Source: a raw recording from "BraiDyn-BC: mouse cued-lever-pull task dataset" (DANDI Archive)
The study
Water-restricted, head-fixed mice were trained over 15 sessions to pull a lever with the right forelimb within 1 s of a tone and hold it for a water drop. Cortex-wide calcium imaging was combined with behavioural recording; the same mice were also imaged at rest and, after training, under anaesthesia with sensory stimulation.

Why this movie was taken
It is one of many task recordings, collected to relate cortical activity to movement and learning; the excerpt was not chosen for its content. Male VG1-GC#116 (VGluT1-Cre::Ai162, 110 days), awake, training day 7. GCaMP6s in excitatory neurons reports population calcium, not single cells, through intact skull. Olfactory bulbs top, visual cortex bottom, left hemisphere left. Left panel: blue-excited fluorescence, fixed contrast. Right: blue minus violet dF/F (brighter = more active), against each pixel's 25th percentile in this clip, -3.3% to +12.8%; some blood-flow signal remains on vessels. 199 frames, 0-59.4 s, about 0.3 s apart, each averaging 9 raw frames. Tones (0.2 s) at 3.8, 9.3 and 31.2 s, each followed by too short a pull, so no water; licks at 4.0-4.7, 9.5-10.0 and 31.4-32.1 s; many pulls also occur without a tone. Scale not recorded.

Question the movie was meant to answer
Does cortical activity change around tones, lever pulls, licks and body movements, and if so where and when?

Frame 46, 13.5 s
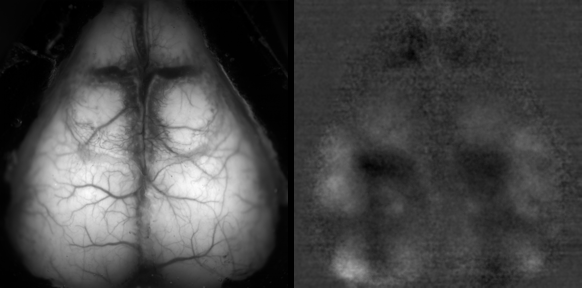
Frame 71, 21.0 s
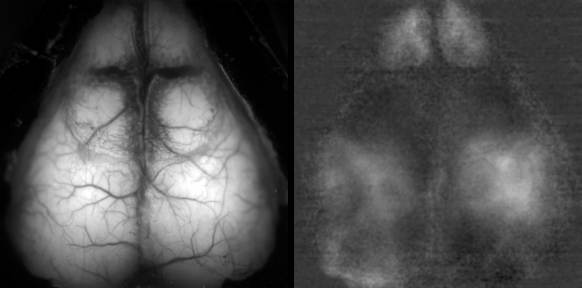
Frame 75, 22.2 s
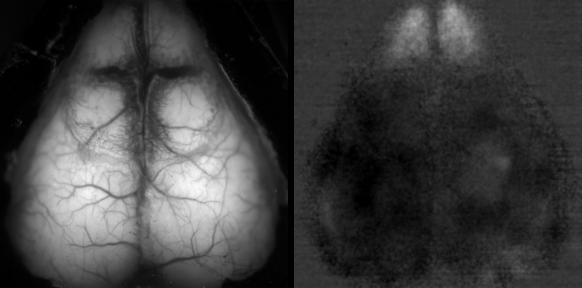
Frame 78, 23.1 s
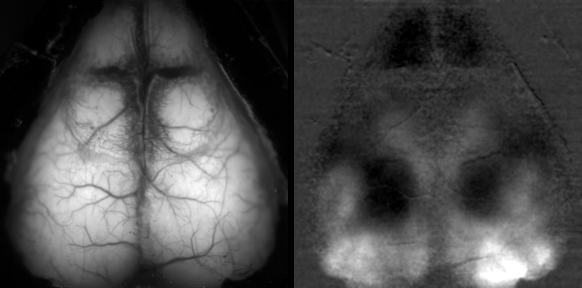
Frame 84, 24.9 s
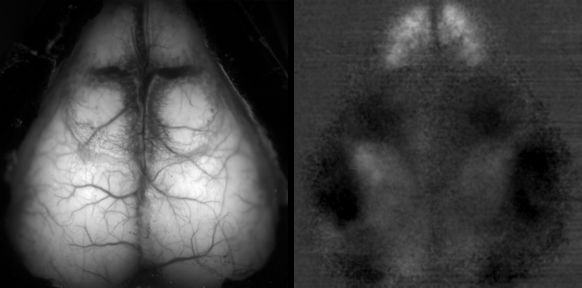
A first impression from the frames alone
Bulb signal repeatedly reaches a trough just before a pull and recovers as the pull begins. Seen: bulbs are low or below reference at 13.5-15.0, 20.1, 23.1, 25.2-26.4, 41.7, 45.6, 50.7-52.2, 54.6 and 57.6-57.9 s. Pulls begin at 14.6, 20.4, 23.8, 26.9, 42.1, 46.5, 52.5, 55.1 and 58.2 s, and bulbs usually recover within about a second of onset. Even the one-frame dip at 48.3 s falls on a pull onset. The notes pair high bulbs with movement but do not treat the preceding trough as an event. Inference: the mouse may pause or slow sniffing before a self-initiated pull and resume with it, linking breathing phase to action initiation. Exceptions are the third tone (bulbs low well before it and slow to recover) and the 35.7 s pull. Abrupt drops could be blood or motion signal.

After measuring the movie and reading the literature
Smell-brain signal is low between lever pulls
In one mouse filmed on three days, the olfactory bulbs brightened about a second after most lever pulls and had usually faded again before the next one, so the low point before a pull is mostly, though perhaps not entirely, the gap after the previous pull.

Breathing was not in these movies, so the first reader's idea of a sniff pause before pulling cannot be decided here. What can be tested is whether the bulb is low before pulls, and whether it is lower than the time since the last pull would give.

It is low. In the main clip the bulbs average 0.75% just before 12 self-initiated pulls, against 3.49% at shifted times, and 11 of 12 pulls are followed by a rise. Counting all onsets, 14 of 16 have a low just before them. Image motion and blood flow are too small to explain this in the main clip. The same mouse, #116, repeats it on two other days. Mouse #119 does so partly, and #125 does not show the rise on time. That makes it clear in one of three mice.

Most of the pattern in #116 follows from when its pulls come. Of its 46 bulb peaks, 43 lie within two seconds after a pull begins, and in 34 of 41 longer gaps the bulb is already low before the next pull. When I compared the bulb before a pull with the same time since the last pull but no pull, #116 was lower by only 0.10 SD (n=30, p=0.045, uncorrected). The same test sees the rise after onset clearly and picks up an added dip of 0.2 SD. So a large separate trough is unlikely.

Several results go the other way. The bulb is still falling in the last second of 29 of 37 gaps in #116. At matched times 21 of 30 pulls are lower, while cortex is not lower and is slightly higher in two regions. In #119 all 8 comparisons are lower, although removing long gaps from the five-clip comparison shrinks the pooled effect to -0.06 SD. A linear pull kernel does not predict the main clip better than shifted pulls. A small pre-pull dip therefore remains open.

My reading is that bulb activity in #116 mostly accompanies pulls or movement and fades between them, about 60% likely. Faster sniffing during movement is a plausible cause, since whole-bulb calcium follows sniffing without odour, but this is inference. Averaging to 0.3 s hides single breaths, display clipping flattens the troughs, and each clip is one minute of a session.

The source paper already describes bulb activity aligned to pulls and likens it to pupil dilation. Mitelut et al. already report less movement before self-initiated pulls. What is left is a modest detail of timing.

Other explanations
A. Pre-pull sniff pause tied to action initiation (first reader). For: mean minimum at -0.3 s; 21 of 30 matched comparisons lower in #116 and 8 of 8 in #119, not matched by a lower cortex. Against: the #116 effect is about 0.1 SD and only p=0.045 uncorrected; per clip p=0.32, 0.31, 0.16; #125 shows none (4 of 7, p=0.94); #119's effect leans on one long active stretch with no pull; no breathing record and 0.3 s frames. About 13%.
B. Mice pull after general stillness or low arousal and the bulb tracks that state. For: body-movement correlation in 5 of 5 awake clips; published decrease of movement before self-initiated pulls. Against: matched cortex is not low. Movement is given only in 2 s bins, so it cannot be separated from pulling. About 20%.
C. Blood flow: implied violet change about ten-fold smaller in the main clip. It is larger in #119 (SD 1.15%, up to 1.5%), so less secure there. About 4%; violet could not be viewed separately.
D. Image motion: shift at most 0.05-0.07 px; correlation -0.15 to 0.21. About 1%.
E. Processing: the 25th-percentile baseline sets what looks 'below reference' and clipping flattens troughs, neither produces the timing. Averaging 9 frames blurs onset by up to 0.3 s and hides breathing cycles. One minute per session is a small excerpt. Remaining about 2%.

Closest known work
Nearest: PMC12307678 (opened at passages), same dataset; pull-aligned OB activity in Fig. 7, likened to pupil dilation. Left as new: only the low between self-initiated pulls and the matched-time test of it.
PMC9671502 Mitelut et al. (opened at passages): widefield calcium before self-initiated lever pulls; mice move less beforehand. No bulb signal found in the passages searched.
PMC3610170 (opened at passages): whole-bulb mitral/tufted calcium in awake head-fixed mice follows sniffing even without odour. No pulls.
PMC7378796 (opened at passages): bulb output neurons lock to sniffing without odour.
PMC9298976 (opened at passages): in rats, stimulation of a reward pathway raises bulb sniffing activity before movement; an increase, not a trough.
PMC6893036 (opened at passages): breathing rate rises with locomotion in head-fixed mice; brain oxygen, not bulb calcium.
PMC7005287 Park et al. (opened at passages): humans start voluntary actions more often in expiration.
PMC13561358 (opened at passages): shows that Park's readiness-potential link came from a movement-onset confound, while the tendency to act in expiration stands.

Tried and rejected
Circular shift of onsets proves locking but not direction, since pulls recur every few seconds. Regression of time-to-low on gap length gave slope 0.76 (54 of 63 gaps), which taken alone favours timing from the next pull; it was not used because low times longer than the gap are lost. Precursor kernel terms add 0.00 to 0.03 cvR2, but 0.13 in #119. Claim in my first draft that cortex shows the same trough: average traces in limb S1 and barrel do, but the matched-time test does not, so it was withdrawn. Claim of a flat floor: withdrawn, most gaps are still falling. One script crashed and was rerun. No separate violet movie.

